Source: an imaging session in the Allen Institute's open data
# One film, two responses: inhibitory neurons of visual cortex in a running and a resting mouse

A mouse watched the same 81-second film twenty times, sometimes running and sometimes sitting still. The inhibitory neurons of its primary visual cortex followed the film in both states, but they did not follow it in the same way. Running raised the activity of nearly all of them, as expected. It also changed which moments of the film made them rise and fall. The cells had a running version of the film and a still version, each repeatable, and the two overlapped only weakly. Responses recorded many minutes apart in the same state were much more alike than responses from opposite states.

Running is often described as turning up the gain of visual cortex while leaving its selectivity alone. For this inhibitory population that description falls well short, whether the cause lies in the brain or in the eyes. The change of version also accompanies what first looks like habituation, and it reverses the relation between a small group of cells and all their neighbours.

## The circuit and the experiment

Inhibitory neurons are a minority in cortex, but they govern when and how strongly the excitatory majority fires. Parvalbumin cells inhibit mainly cell bodies, and somatostatin cells mainly dendrites. VIP cells mostly inhibit other inhibitory cells, especially somatostatin cells. Lamp5 and Sncg cells make up most of the rest. Inhibitory cells receive visual drive, much of it through nearby excitatory neurons, together with signals about arousal and movement.

In this adult female mouse, the calcium indicator jGCaMP8s was targeted to inhibitory neurons of all classes. Eight planes, from 40 to 306 µm deep, were imaged about 9.5 times a second under a patch of primary visual cortex 400 µm wide. This spans roughly layer 1 to the bottom of layer 2/3. After dim cells and possible second sightings of a cell were set aside, 430 neurons remained. Their classes are unknown, so every class name attached to a result below is a guess.

The mouse was head-fixed on a wheel and had no task. It saw 76 minutes of film: 28 clips shown once, the twenty showings of the repeated film, then 27 more single clips. Only about seven seconds at each end were free of film, too few to describe spontaneous activity. During the repeats the mouse spent about ten minutes running (above 5 cm/s) and nine minutes still. Every moment of the film was seen at least three times in each state, and running was not tied to particular scenes (p = 0.37). From the last three showings, which held about 40% of this running, to the end of the session the mouse ran almost without rest.

Activity is given in standard deviations (SD) of each cell's own signal. Film times allow for a 2.0-second offset in the stimulus log, after which the cells responded within about 0.15 seconds of a new clip. The focus drifted about 15 µm over the session, so most comparisons use the 27 minutes of repeats, when the two states alternated.

## Movement recruits almost every inhibitory cell

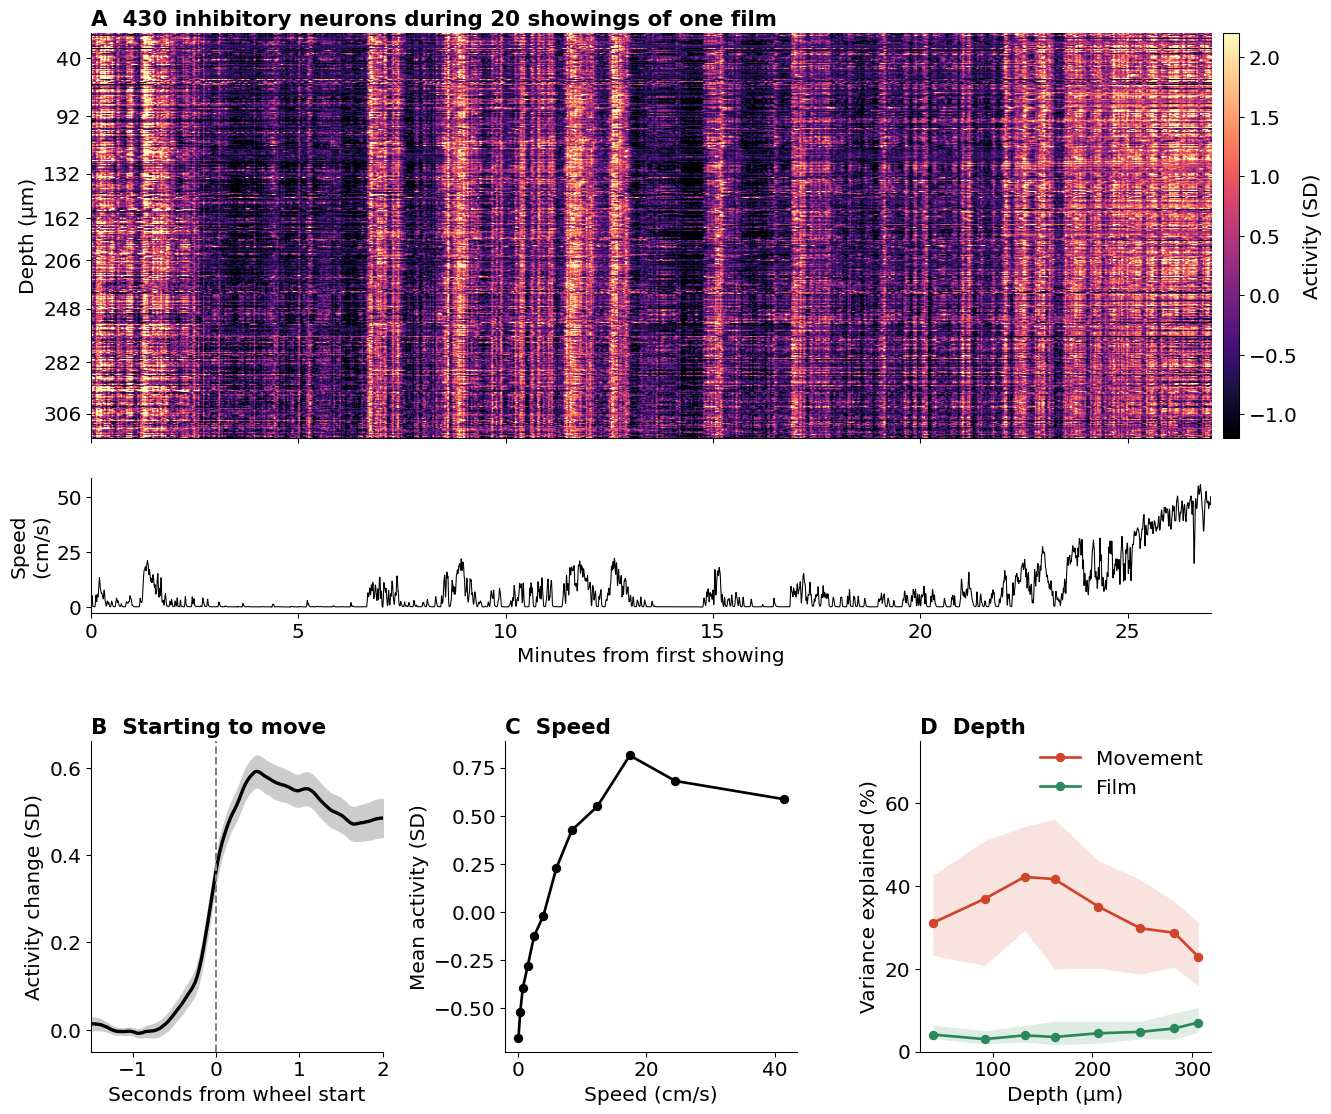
The strongest influence on these visual neurons was the mouse's own movement (panel A). Of the 430 cells, 418 were significantly more active during running than during stillness, and one was significantly less active. The median rise was 1.2 SD. On held-out showings, movement explained a median 32% of a cell's variance. The film explained 4%, or about 7% when its effect was allowed to vary with state. The film's share was small but widespread: 99% of cells followed it more reliably than chance.

The cells did not wait for the wheel. Across 93 starts from rest, their activity began its steep climb about 0.2 seconds before the wheel turned and was halfway to its peak as it did (panel B). Slow steps were enough. Half the full rise came by 4 to 5 cm/s, and the rise levelled off near 20 cm/s (panel C). Activity appears to fall at higher speeds because nearly all such running came in the last three showings, when the signal at any given speed was lower.

The balance shifted with depth (panel D). At 92 to 162 µm, where cell bodies were small, movement explained 40% of variance and the film 3.5%. At 248 to 306 µm, among larger cells, the figures were 28% and 6%. This would fit a change from VIP-rich upper tissue to deeper tissue with more parvalbumin and somatostatin cells.

Movement of the brain is an unlikely source of the rise. Cells drifting into focus and cells drifting out of it rose equally, whereas a focal shift should push them opposite ways. With the glow of the surrounding processes, the neuropil, fully subtracted, 96% of cells still rose, by a median of about 0.8 SD.

Other work shows that running excites VIP, somatostatin and parvalbumin cells alike during visual stimulation, while somatostatin cells largely lose this response in darkness (Pakan et al., 2016). In front of a grey screen, several inhibitory types prefer rest (Bugeon et al., 2022). Their near absence here may reflect the continuous film. The early rise suggests an internal signal, although the mouse may shift its posture before the wheel turns. Cholinergic and noradrenergic axons are good candidates, because both become active before walking begins (Reimer et al., 2016).

## The same film evokes two different patterns

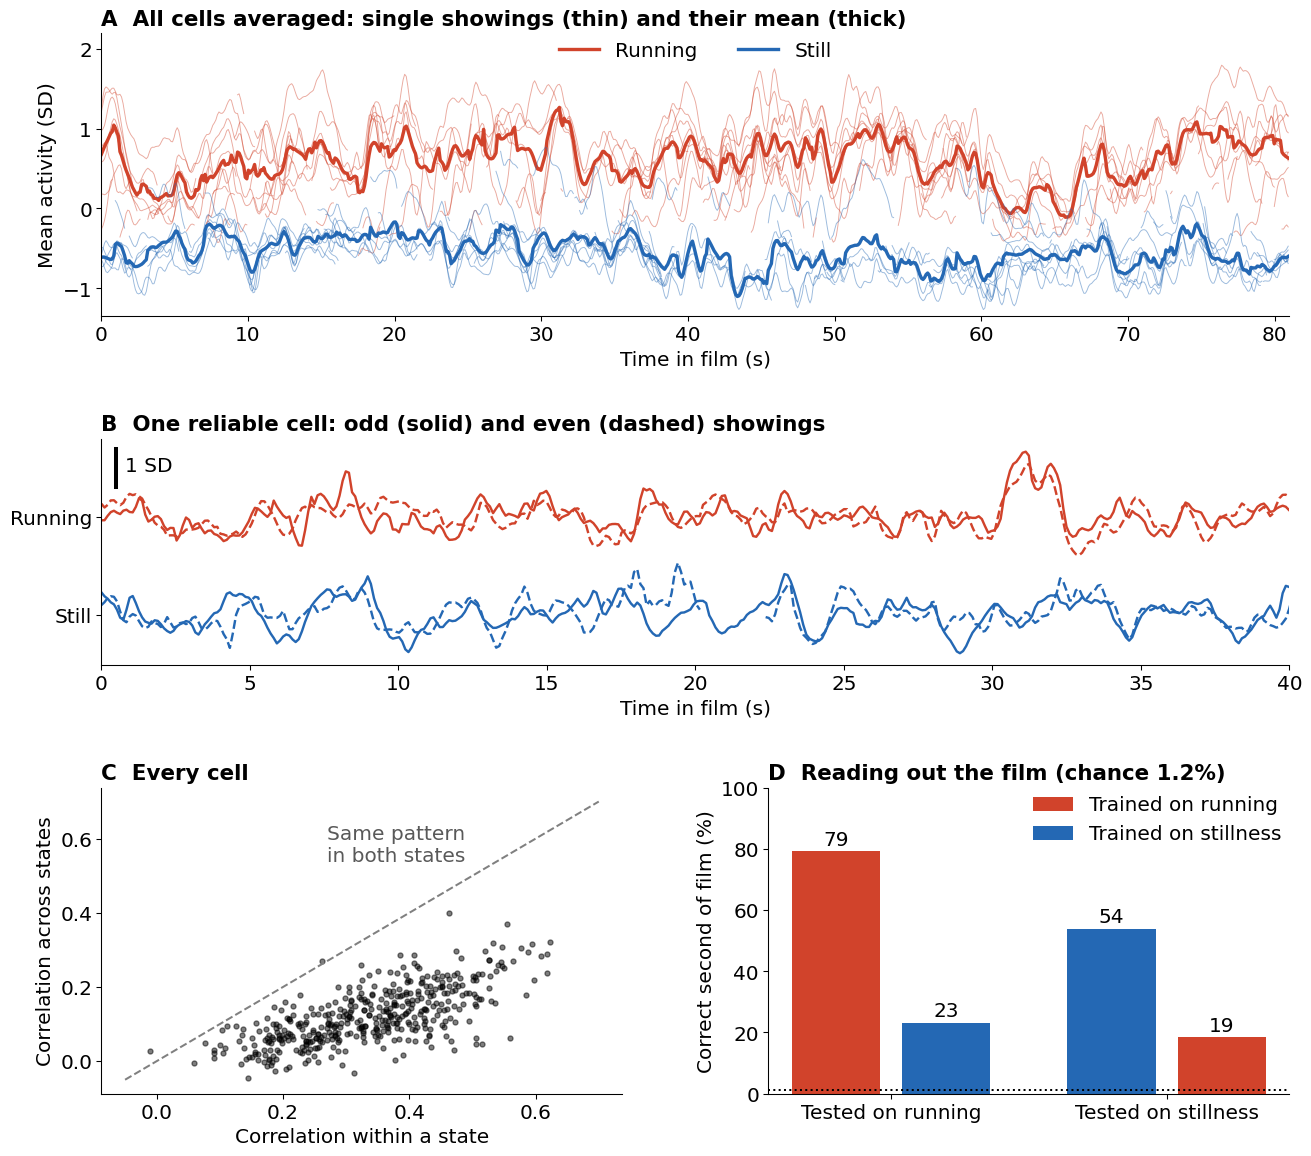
If running only added activity or multiplied responses, the red and blue traces in panel A would have their peaks and troughs in the same places. Often they do not. During running, the population surged at about 31 seconds and fell into long lulls at 2 to 7 and 61 to 66 seconds. During stillness the surge and the long lulls were largely missing, and sharp dips appeared at about 10, 24 and 43 seconds. The effect of running therefore depended on the scene. It added about 0.8 SD in the lulls and about 1.5 SD at the surge.

Single cells behaved the same way. Panel B shows an especially clear example, and panel C shows them all. For fluctuations lasting up to a few seconds, a typical cell's response correlated at 0.41 between separate sets of running showings and at 0.26 between sets of still showings. Across states it correlated at only 0.11. In 91% of cells, agreement across states was lower than agreement within either state.

Noise lowers all these values, so it helps to rescale them such that 1 means an identical underlying pattern, whatever its size. On this scale the running and still versions had a similarity of 0.36, with a standard error of 0.07. Early and late running scored about 1, slow and fast running 0.95, and early and late stillness 0.86. When the record of behaviour was shifted in time, the similarity was typically 0.98 and never fell below 0.68 in 200 tries. Some gain change was present too: the running version was about 1.5 times larger, or 1.2 times without the first two and last three showings.

The difference would matter to any circuit reading these cells. A decoder trained on running identified the exact second of the film in 79% of held-out running moments, against a chance level of 1.2% (panel D). Trained on stillness, it managed 23% of those moments. For still moments, the scores were 54% with matching training and 19% without. The resting mouse's cortex was therefore still seeing the film, and the two versions had a common core, but most of the readout failed to transfer.

The low similarity appeared in every plane (0.30 to 0.43). It remained with full neuropil subtraction (0.35), with the excluded cells restored (0.36), and in showings 3 to 17 alone (0.34). Delaying one version did not improve the match. Nor could thresholding and filtering turn one population response into the other.

The eyes are the rival that cannot be dismissed, because no measurements of them were available. Gaze, eyelids or pupil might differ between states and alter the image on the retina. A small gaze shift seems insufficient. Cells 300 µm apart, which should view somewhat different parts of the screen, had group responses with similarities of 0.70 to 0.92 within a state. The same groups matched themselves at only 0.34 to 0.53 across states. A larger shift or a change in pupil size remains possible.

My best guess is that much of the difference is inherited. Arousal already alters the output of the retina (Schröder et al., 2020). In the thalamus, running favours fast-changing stimuli and particular cell types (Aydın et al., 2018), and behavioural state changes responses to films (Spacek et al., 2022). A new weighting of visual channels would make different scenes effective, and inhibitory cells that pool local activity would all report the change together.

## The two versions trade places within seconds

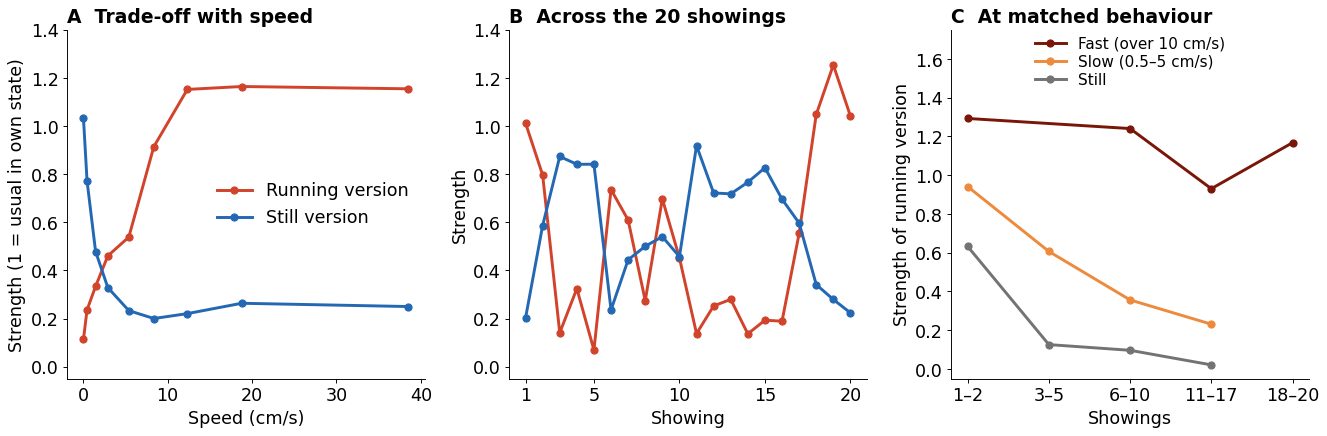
Activity at any time can be described as a mixture of the two versions, with a strength of 1 meaning that a version is as strong as usual in its own state. The two had different thresholds (panel A). The still version was fragile, losing half its strength at only 1.5 cm/s. The running version reached half its maximum at around 5 cm/s and levelled off by 12 cm/s. Tripling the speed from there made little further difference, so this pattern marks a state more than it measures speed.

At the start of 18 running bouts, the still version collapsed within about a second and the running version built up over two to three seconds. After 20 stops in which the wheel stayed at rest, the running version faded over two to three seconds, and the still version was back in about three. When a bout trailed off in stray steps, the still version stayed weak for several seconds longer. These timings are rough, since the bouts were few.

The running version thus lagged the wheel by a few seconds in both directions, which would suit a neuromodulator. Cholinergic activity in cortex stays high throughout walking and decays gradually afterwards, but so does pupil size (Reimer et al., 2016). The timing therefore fits both a central and an optical explanation.

## The early response fades by more than movement explains

The first three showings look like textbook habituation. Mean activity fell from 0.58 SD above the average for the repeats to 0.56 SD below it, and the running version shrank from a strength of 1.01 to 0.14. The mouse had also settled down. It was still for 26% of the first two showings and 74% of the next three. But its early movement was mostly slow stepping, and the loss of that movement accounts for only about a third of either fall. Even within still moments, activity dropped by about 0.6 SD after the second showing, though the drifting focus may contribute to that.

The cells had not simply stopped answering the film. As the running version faded, the still version took its place (panel B). By the twentieth showing mean activity was 0.67 SD above average and the running version was back at 1.04. The mouse was by then averaging 44 cm/s, against 3 cm/s in the first showing.

Fast running preserved the running version best (panel C). Above 10 cm/s, its strength slipped from 1.29 in the first two showings to 0.93 in showings 11 to 17, at similar speeds. It recovered to 1.17 in the last three, when the mouse ran twice as fast and hardly paused. The cells could still produce nearly the full response after 25 minutes of the same film.

The loss was far greater when the mouse moved little. During slow stepping, the running version fell from 0.94 in the first two showings to 0.23 in showings 11 to 17, again at similar speeds. Early on it even persisted through pauses, at 0.63, compared with 0.02 later. Shorter pauses do not explain this, since the contrast remained when only the first few seconds after stopping were compared.

The “running” version thus does not strictly require running. It probably belongs to an alert state that running brings on, although alertness was not measured. While the film was fresh, the mouse may have stayed alert without moving, and later it needed vigorous movement to reach the same state. This reading rests on two showings, with just 42 seconds of stillness, and a single sequence of showings cannot separate familiarity from the passage of time.

On the scale of seconds, a new clip raised population activity by about 0.2 SD, with a significant rise in 40% of cells. The rise had faded within two seconds, perhaps as the cells' inputs adapted to the new scene. Changes over the full hour cannot be read as adaptation, because the drift carried many cells into or out of focus.

## Most cells rise and fall together

Although the population must contain several cell classes, much of its film response was shared. For fluctuations lasting up to a few seconds, one common time course held about half of the repeatable variance in either state (49% running, 48% still), and at least 95% of cells followed it with the same sign. With full neuropil subtraction its share was about 35%. The state changed that time course, but left the cells about equally united.

Fluctuations that the film and the wheel could not explain were also shared. Their mean correlation between pairs of cells was 0.11 in both states, so running did not make these cells more independent. The correlation fell from 0.14 for pairs within 100 µm of each other sideways to 0.08 beyond 300 µm. Its absolute size is uncertain, because full neuropil subtraction lowered the mean to 0.04, again in both states.

The cells most involved in the shared fluctuations were also those most involved in the shared film response (correlations across cells of 0.87 running and 0.84 still). Beyond this common mode, the cells differed without sorting into clear groups. Divisions into three to seven groups reproduced poorly between the early and late clips.

Pooling is the likely mechanism. Parvalbumin cells are known to be broadly tuned, although their connections retain some specificity (Znamenskiy et al., 2024). Cells that sum overlapping sets of excitatory neighbours will inherit whatever those neighbours share, whether the film caused it or not.

## A few cells oppose the rest during running

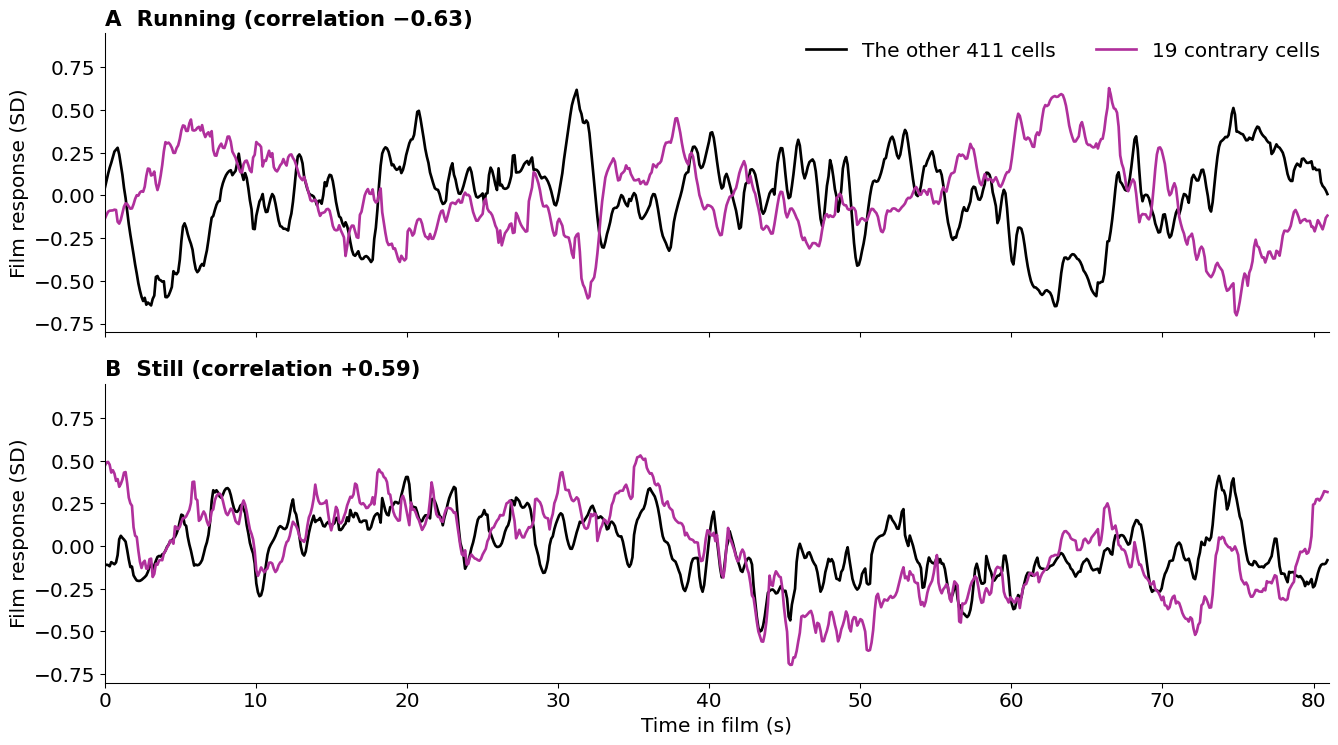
Nineteen cells, about 4%, tended to move against the population during the clips shown once, when the mouse was mostly on the move. The repeated film gave an independent test of them. During running, 16 of the 19 again opposed the majority. Their average response climbed during the long lulls and dropped at the surge near 31 seconds, correlating at −0.63 with that of the other cells.

During stillness the opposition disappeared. Eighteen of the 19 now followed the majority, and the group correlation was +0.59. These were not cells that prefer rest, since all 19 were more active during running, by the usual median of 1.2 SD. Thirteen lay in the top three planes, which held 41% of all cells.

Subtracting too much neuropil can create false opposition, but the reversal was also present in uncorrected fluorescence (−0.40 running, +0.65 still). The opposition lay mainly in swings lasting several seconds. For faster fluctuations it was weak and depended on the neuropil correction.

Two known classes are plausible candidates. VIP cells respond to weak contrast and are suppressed by strong contrast, in a manner complementary to somatostatin cells (Millman et al., 2020). Sncg cells are excited by running and suppressed by visual stimuli (Bugeon et al., 2022). One guess is that at rest the contrary cells simply share their neighbours' excitation. During running, effective scenes may recruit enough inhibition, perhaps from somatostatin cells, to push them down. They would then be released whenever the scene stopped driving the majority. The film's images were not available, so whether the lulls were low in contrast is unknown.

## What this adds to the picture of inhibition

In this one mouse, behavioural state set the level of inhibitory activity, the moments of a film that drove it, and the sign of the relation between some inhibitory cells and the others. Averaging all twenty showings would blend two distinct responses and count their difference as noise.

The session does not show where the two versions arise, or whether excitatory neurons share them. If the eye is the source, holding pupil size fixed and accounting for gaze should bring them together. If the thalamus is, its axons in cortex should already carry both. If neither holds, the cortex itself is choosing different moments of the same film to answer with inhibition.

